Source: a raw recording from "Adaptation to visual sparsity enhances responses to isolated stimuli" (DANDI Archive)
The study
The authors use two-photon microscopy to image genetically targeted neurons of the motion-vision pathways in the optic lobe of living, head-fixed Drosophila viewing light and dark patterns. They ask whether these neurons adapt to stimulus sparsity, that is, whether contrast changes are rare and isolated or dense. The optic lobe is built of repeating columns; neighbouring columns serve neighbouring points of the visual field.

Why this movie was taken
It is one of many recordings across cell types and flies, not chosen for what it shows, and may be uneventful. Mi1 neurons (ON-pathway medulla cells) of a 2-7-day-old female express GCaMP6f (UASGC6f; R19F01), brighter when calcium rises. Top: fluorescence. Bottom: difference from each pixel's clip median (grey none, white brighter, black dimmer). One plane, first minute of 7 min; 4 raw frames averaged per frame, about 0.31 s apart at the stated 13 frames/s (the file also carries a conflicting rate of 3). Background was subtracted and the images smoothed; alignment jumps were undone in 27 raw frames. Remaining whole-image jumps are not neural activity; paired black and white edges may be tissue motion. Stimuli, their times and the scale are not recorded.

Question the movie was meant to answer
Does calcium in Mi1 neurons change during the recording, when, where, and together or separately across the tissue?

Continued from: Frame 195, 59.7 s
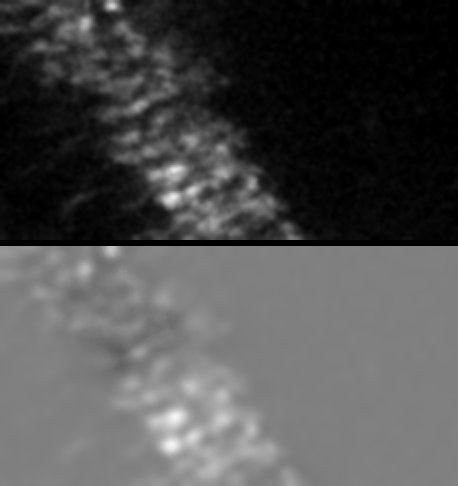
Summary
Mi1 neurons repeat across the medulla, each carrying brightness from one visual point. From other work, light increases reduce L1's glutamate release, freeing Mi1 from inhibition shared among glutamate and GABA synapses [PMC6845231]; Mi1 depolarises, calcium enters, and it excites T4 motion detectors. GCaMP6f reports that calcium. The brain also slides and leaves the plane repeatedly, but it returns often enough to compare the same columns. The band dims over the first 3 s and jumps three- to five-fold at 3.7 s. Broad, brief calcium rises follow at 6.8, 19.1, 24.9, 31.1, 36.9, 43.4, 49.2 and 55.4 s, about 6 s apart except for one place near 13 s where the band is out of plane. Between them, groups of columns change on their own: the paired-streak cluster brightens at 8.0 and 10.2 s, two groups brighten around a quieter middle at 29.5 s, the cut end rebounds at 31.7 s as most columns decline, and cluster and farther group exchange dominance between 38.5 and 41.5 s. At 59.7 s the farther columns are bright and the cluster is dim.

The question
Yes: Mi1 calcium changes, both together and separately. The shared rises are very probably visual responses. Another fly's Mi1 band, recorded in the same way, shows the same dip, jump and sequence of peaks 0.6 s later (0.9 s at one), and the two records correlate at 0.70 at that lag, far above chance alignments; two brains would not share motion. The rises also occur, and often decay, in nearly unchanged planes. Separate changes rest on matched views: the reversal from 38.5 to 41.5 s, the opposite changes from 7.1 to 8.0 s and from 55.4 to 55.7 s, and 31.1 against 59.7 s, when the farther group is bright both times but the cluster falls to a third. A tilt could exaggerate these. Onsets hidden by motion and the stimulus itself cannot be determined, and the periods from 4.6 to 5.5 s and 10.8 to 13.2 s show another arbor depth.

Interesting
1. Broad rises recur about every 6 s and mostly fall by half within about 1 to 2 s, in two flies. I am confident they follow a shared visual sequence, less so that each is a full-field light increase. Logging the stimulus would decide; comparing isolated with dense changes in the same cells would then test sparsity.

2. Neighbouring groups differ between and within these rises: the far end peaks at 49.2 s before the cut end at 49.5 s, but the cut end peaks first at 55.4 to 55.7 s. Local light changes could do this, as could surround inhibition between columns. I am fairly confident of the differences, not their cause. Mapping each column's receptive field, then stimulating one point with and without blocking inhibitory input, would separate these.

3. From about 27 s the band slides and leaves the plane roughly every 1.9 s (17 times), a rhythm not evident in the other fly. It is probably muscle-driven, but nothing here shows the muscle. Filming the fly and co-expressing a calcium-insensitive red protein would test this and remove the motion from the calcium signal.

